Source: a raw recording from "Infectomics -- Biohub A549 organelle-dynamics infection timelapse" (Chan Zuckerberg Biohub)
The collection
Live A549 human lung adenocarcinoma cells were imaged in 3D over time on Mantis, a combined label-free and light-sheet microscope, to record organelle dynamics during infection. With this marker there are 45 dengue fields (five wells) and 9 uninfected control fields (one well). Fields of one well can overlap, so they are not independent replicates. Nobody chose this recording for what it shows.
This movie: dengue virus, MOI 5. Left panel: fluorescence, green = TOMM20 (mitochondria), magenta = pAL40 (viral infection reporter). The record does not explain pAL40; from general knowledge, flavivirus sensors of this kind are anchored in the endoplasmic reticulum and move into the nucleus once cut by the viral protease. Right panel: label-free phase of the same field, one plane. 67 frames, 30 min apart, 4 to 37 h after infection (taking the archive's 'hours post perturbation' as the first frame); 0.227 µm per pixel. Frame 59 is empty (black); phase is missing in frames 44 and 62. Fluorescence is a projection that may not span the cells' whole depth, shown at gamma 0.7 with fixed contrast; the brightest parts can saturate. Bleaching, drift and focus are uncorrected.

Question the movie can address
What happens, if anything, to reporter distribution, mitochondria and cell shape over this period, and does it differ between cells?

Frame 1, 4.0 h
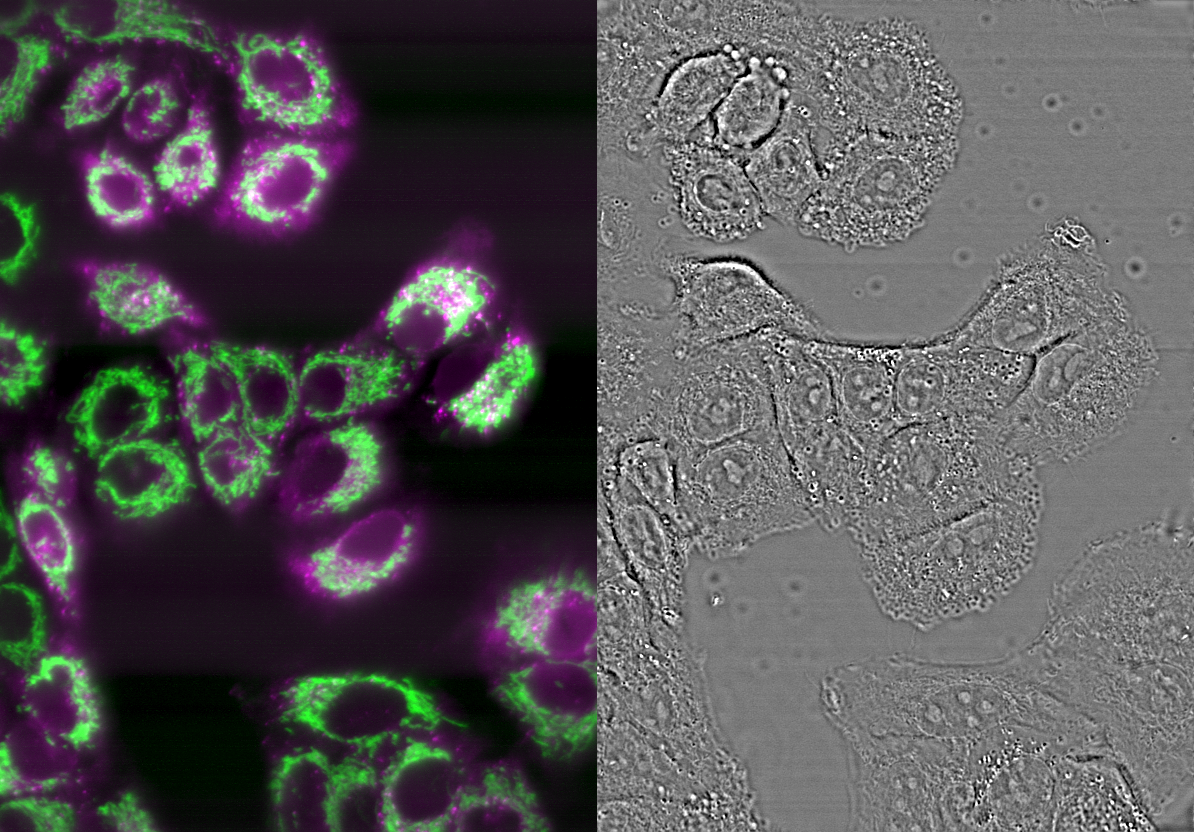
These A549 lung epithelial cells grow as flat islands with bare gaps between them, and most look healthy 4 h after dengue was added. TOMM20, an import receptor of the mitochondrial outer membrane, shows threads and short tubules. In some cells they ring the nucleus, while in others, such as several along the island's free edge, they gather to one side. Phase shows intact nuclei with prominent nucleoli and thin, spread margins; only a couple of cells in the upper cluster are compact and thick-edged, with blebs beside them.

From other work, dengue enters by endocytosis, translates its RNA at the ER and cuts its polyprotein partly with the NS2B-NS3 protease, before replicating in remodelled ER membrane. If pAL40 works as similar sensors do, protease activity would release it from the ER into the nucleus. Here the reporter is mostly cytoplasmic, with perinuclear haze and puncta, and its level varies widely between cells, probably from unequal expression. Several nuclei already carry a dim to moderate signal, strongest in bright cells. This early, that could be leak, uncut background or out-of-focus cytoplasm, so each cell is best judged against its own starting nucleus-to-cytoplasm contrast.

The movie can test whether that contrast flips, in which cells, and whether mitochondria and shape change with it.

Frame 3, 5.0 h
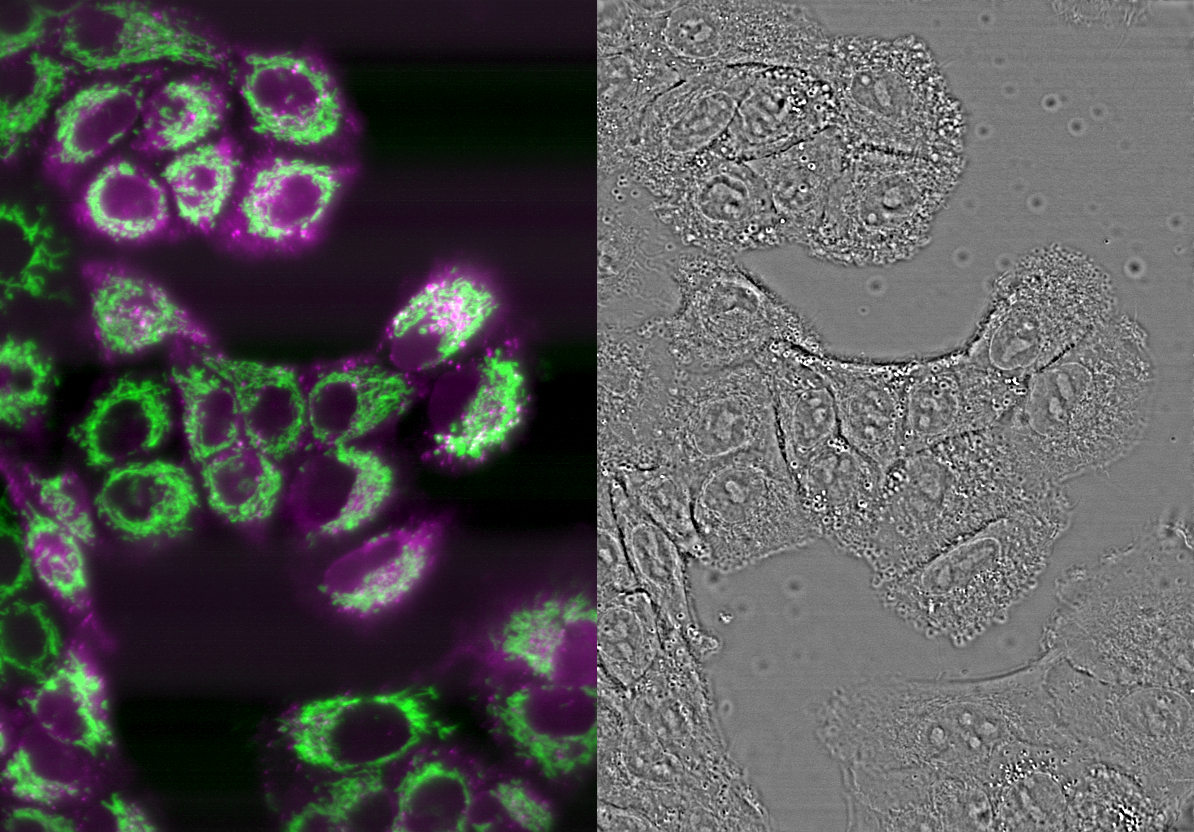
The two compact cells in the upper cluster are recovering rather than dying. By 4.5 h they have begun to flatten, and by 5.0 h the blebs have mostly gone, their margins join the neighbouring sheet, and their nuclei look broader with distinct nucleoli. Their mitochondria open out with them, from tight small rings into wider threaded networks. This side-by-side, matched re-spreading suggests they are daughters of a recent division rebuilding adhesions and cortex, although the division itself came before the movie. Their early blebbing should therefore not be read as viral damage.

Elsewhere the island's cells keep their contacts and shift only slightly, and the free-edge cells hold their mitochondria to one side throughout this hour, which is too short to tell lasting polarity from a passing arrangement. The pAL40 signal has not flipped in any cell: nuclei that were moderately bright remain so, and dim ones stay dim. That fits too little viral protease at 5 h to register, but it cannot tell infected cells from uninfected ones.

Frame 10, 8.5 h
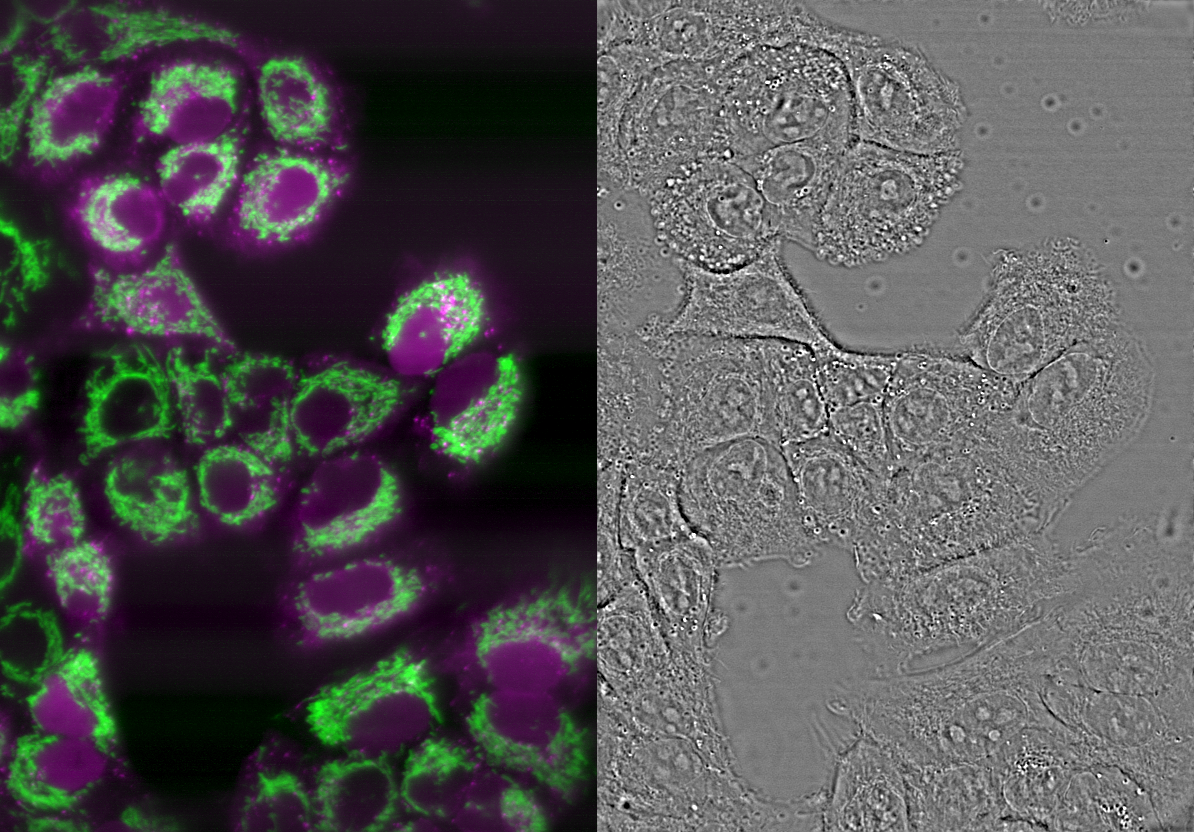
Several cells now show the reporter shift expected from viral protease activity. In the upper free-edge cell, nuclear pAL40 holds steady to about 7.5 h, overtakes the cytoplasm at about 8 h and is roughly 45% above its 7 h level by 8.5 h, a smooth fill. Nuclei in the upper cluster and both lower groups also brighten, while the cluster's cytoplasmic haze fades. Probably early-made NS2B-NS3 is cutting the sensor: a comparable ER-anchored reporter began moving at about 8 h in dengue-infected U2OS cells and not in mock cells (PMC9640912), and no such rise occurs in two uninfected fields of this experiment. The free-edge neighbour keeps a dim nucleus, and most central cells stay dark, so the response is uneven; low expression could hide cleavage.

Mitochondria remain threaded, with no general fragmentation. They shift around nuclei in both directions: one cluster cell goes from ring to crescent, while the oval cell at the island's lower edge goes from crescent to ring, so one-sidedness is a changeable arrangement.

A central cell rounds by 5.5 h, divides by 6 h and its daughters re-spread by 7 h. The island also extends to meet the lower sheet, so growth and motility continue.

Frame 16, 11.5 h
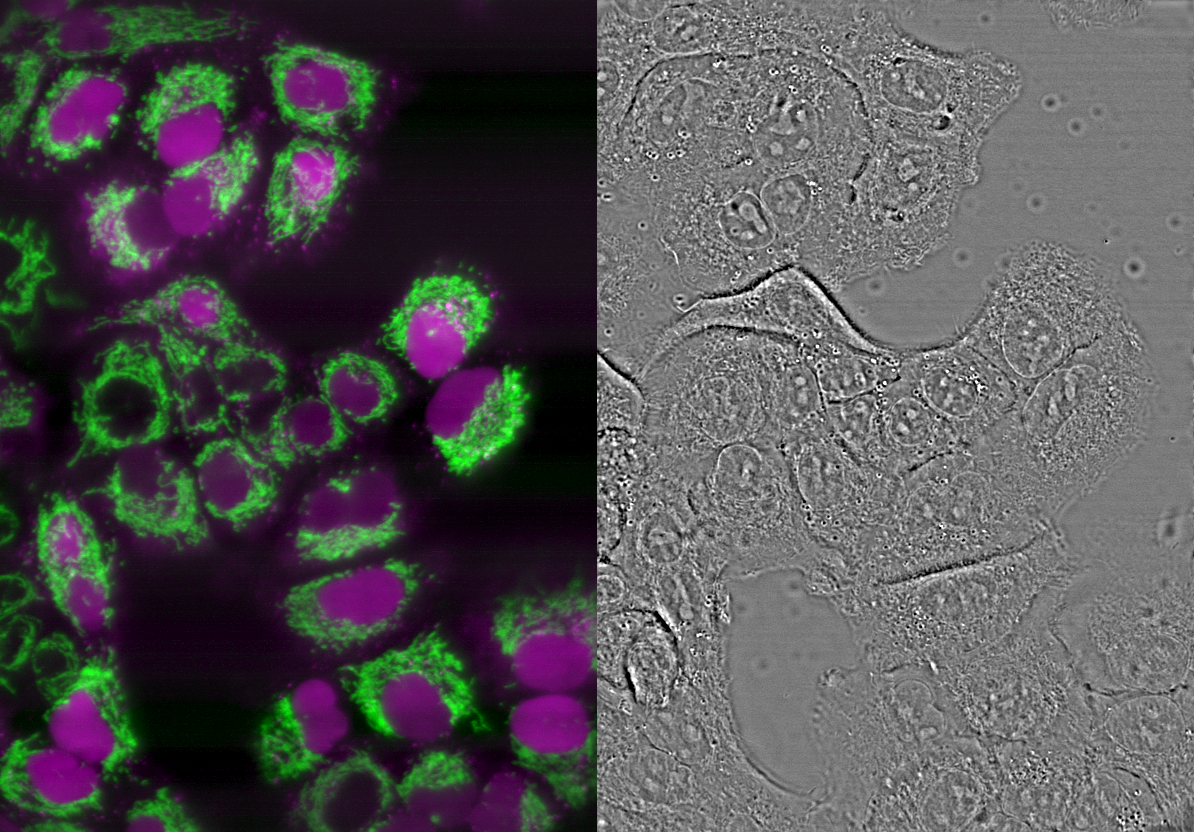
More cells now join the viral-protease response, because pAL40 builds up in nuclei that had lagged. The free-edge neighbour, dim at 8.5 h, gains a smooth nuclear fill that nearly doubles by 11.5 h, and the oval cell below follows from about 10 h. The cell bridging upper cluster and island shifts from diffuse cytoplasmic haze to a distinct nuclear signal. Gradual brightening over hours fits accumulating cut reporter; new reporter synthesis could add to it. At this dose and this early, the lag probably reflects when each cell was infected and how much sensor it makes, rather than new virus passing between neighbours. One central cell with ringed mitochondria stays dark, and one upper-cluster nucleus remains dimmer than its neighbour, so timing or expression still differs.

Near the free edge, a central cell rounds at 9.5 h and divides by 10 h. Its daughters flatten, and their nuclei brighten by 11.5 h, perhaps through re-import after the nuclear envelope reforms plus continued cleavage. A lower-left cell rounds at 11 h, probably for mitosis.

Mitochondria remain threaded and margins spread, including in strongly responding cells, so reporter activation precedes any obvious damage.

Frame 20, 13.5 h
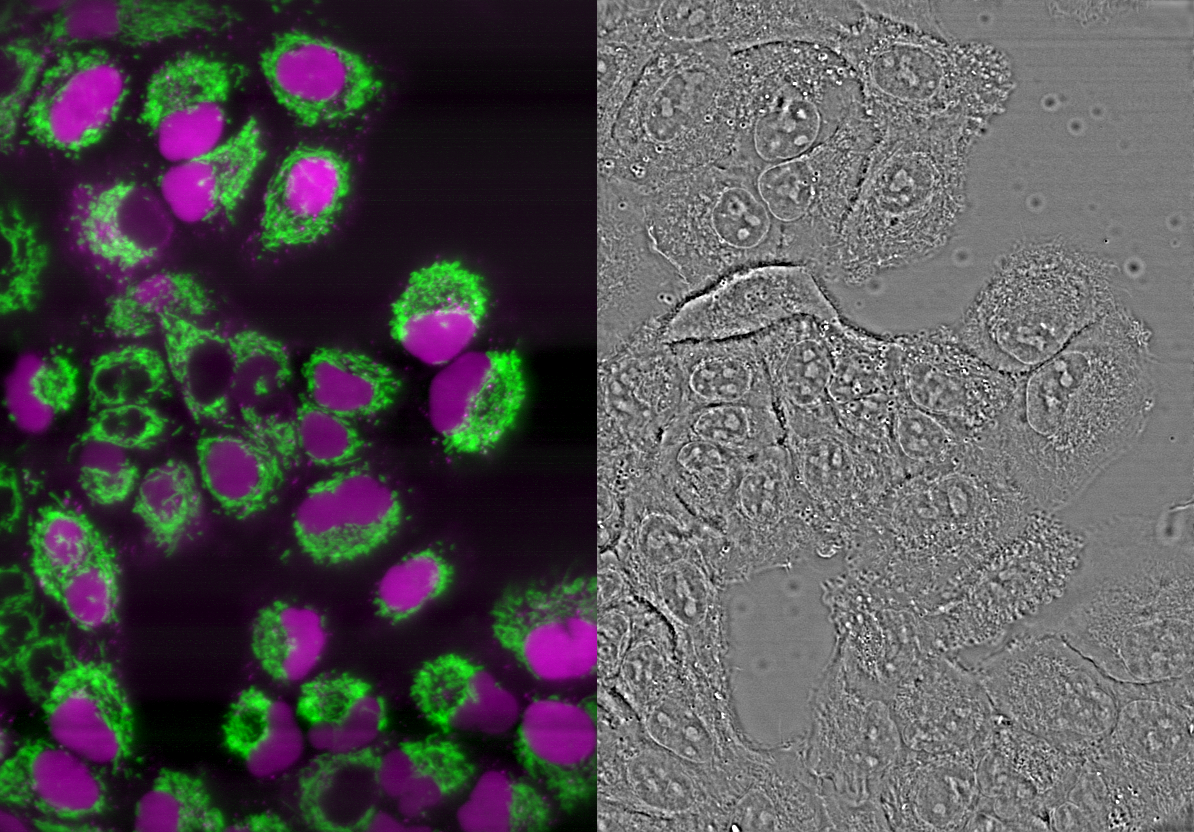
Cells carrying nuclear reporter are still cycling, so whatever viral protease activity they have does not block mitosis by 13.5 h. The oval cell below the island, bright-nucleated at 11.5 h, rounds with a metaphase plate at 12 h as its pAL40 disperses and dims. Its two daughters have separated by 12.5 h with nuclear signal already returning, and by 13.0 h their compact nuclei outshine the parent's. This fits nuclear envelope breakdown releasing soluble, already cut reporter, then re-import, so part of a daughter's brightness need not be new cleavage.

The dark central cell also rounds at 12 h and divides by 12.5 h, but both daughters stay dark despite rebuilding nuclei, so mitosis alone does not produce the nuclear signal. The cell below divides by 13 h, giving dim daughters; a lower cell probably divides too.

Non-dividing upper-cluster nuclei brighten further, supporting continued cleavage. The bridging cell is the exception: from 12.5 h its distinct nuclear patch blurs into haze although it stays stretched and does not round, so a brief loss of nuclear containment or a thickening cell body could explain it. Mitochondria, partitioned between daughters, remain threaded.

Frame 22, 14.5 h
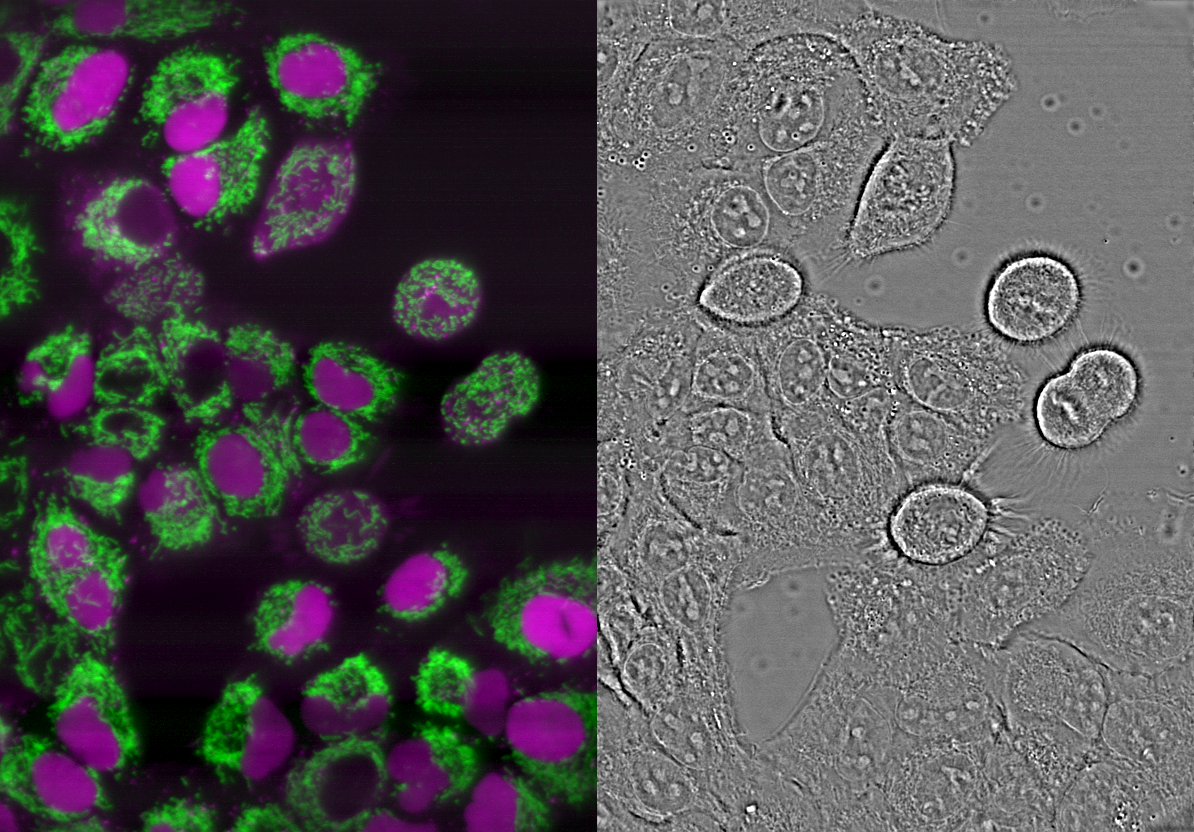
A burst of mitosis now reaches some of the strongest pAL40 responders, so a high nuclear signal still does not stop cells from entering division. The large oval cell below the central island loses its nuclear fill by 14 h while still partly spread, then rounds by 14.5 h. The lower-edge cell of the upper cluster shows the same loss while still tapered. Nuclear envelope breakdown therefore probably releases the reporter before rounding finishes, so this fading does not mean that viral protease activity is falling. Both free-edge cells are flat with filled nuclei at 14 h and round by 14.5 h; the lower one is already furrowing. Retraction fibres still tether the rounded cells to their former footprint.

Their mitochondria change from dense crescents to short, scattered pieces, as expected from mitotic fission and redistribution, while non-dividing neighbours keep their networks.

The bridging cell regains a compact nuclear patch at 14.0 h, so its earlier blurring was temporary; by 14.5 h it has rounded and the patch has dispersed, this time probably through mitosis.

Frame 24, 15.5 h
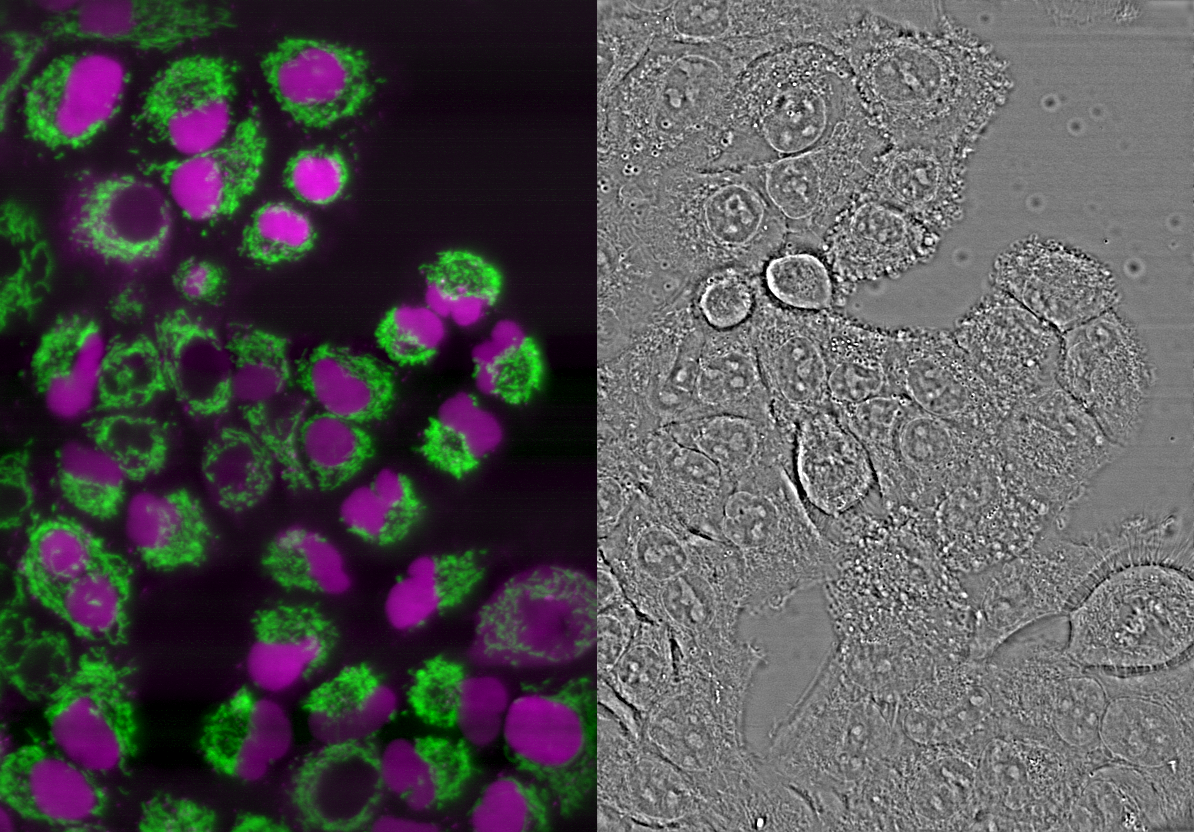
The strongest pAL40 responders complete division and rebuild functional nuclei, so the reporter's mitotic loss is reversible. Both free-edge cells and the oval cell below the island have separated by 15 h, and their daughters' nuclei have already refilled, as expected if pre-cut reporter is re-imported. By 15.5 h the free-edge nuclei are larger, partly lobed and less intense, probably because expansion and flattening spread the reporter out, not because protease activity fell. The upper-cluster pair lags: still mostly diffuse at 15 h, its compact nuclei are intense by 15.5 h.

Mitochondria in the free-edge daughters regather from scattered pieces into dense, one-sided networks as the cells spread and rejoin neighbours, showing normal post-mitotic recovery.

The bridging cell has divided too; one daughter regains a small nuclear signal, reviving the possibility that its parent was responding, while its sibling stays faint.

Mitosis continues: a central cell and the very bright right-hand cell lose their nuclear fill by 15.5 h as they round, the latter trailing retraction fibres.

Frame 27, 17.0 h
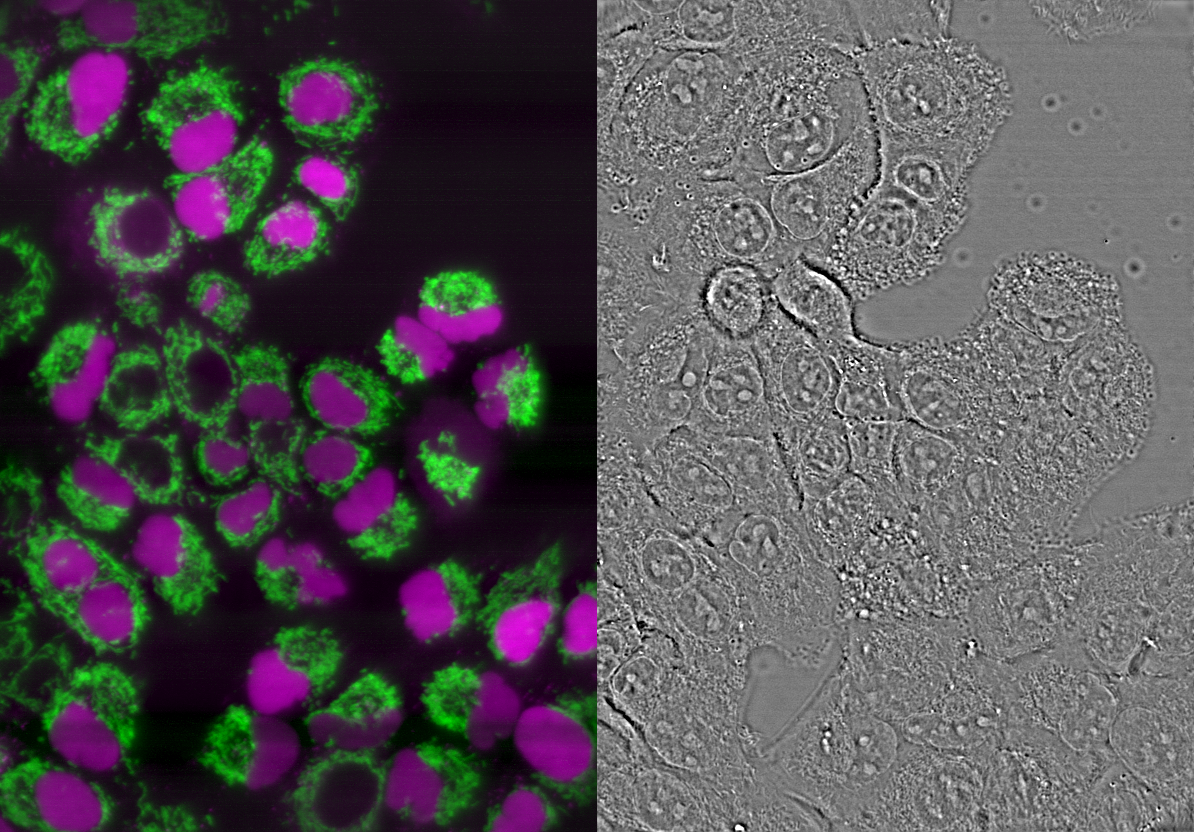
One free-edge daughter abruptly loses nuclear containment of pAL40. Its lobed nucleus is still filled at 16.5 h, but by 17.0 h the reporter is thinly diffuse across the cell and its mitochondria have collapsed into a ragged clump. Its parent divided only about 2 h ago and phase shows no rounding, so another mitosis is unlikely. Nuclear envelope rupture is my best guess: in uninfected fibroblasts, nuclear blebs typically form within 12 h of mitosis and usually precede rupture (PMC13761373). Early death is possible. Retained diffuse signal argues against complete lysis; refilling would indicate repair.

The central cell and very bright right-hand cell instead divide by 16 h and their daughters refill their nuclei, as earlier responders did. The upper-cluster pair also flattens, with nucleoli clear again. The bridging daughters re-spread slowly: the one with nuclear signal tapers while its faint sibling stays round.

Below the island, one daughter of the large oval cell that divided by 15 h has a ragged, irregular nucleus amid coarse granules; because the shape appeared within an hour or so of division, imperfect nuclear reassembly is as plausible as viral stress. Several cells still have dark nuclei, and most mitochondrial networks persist.

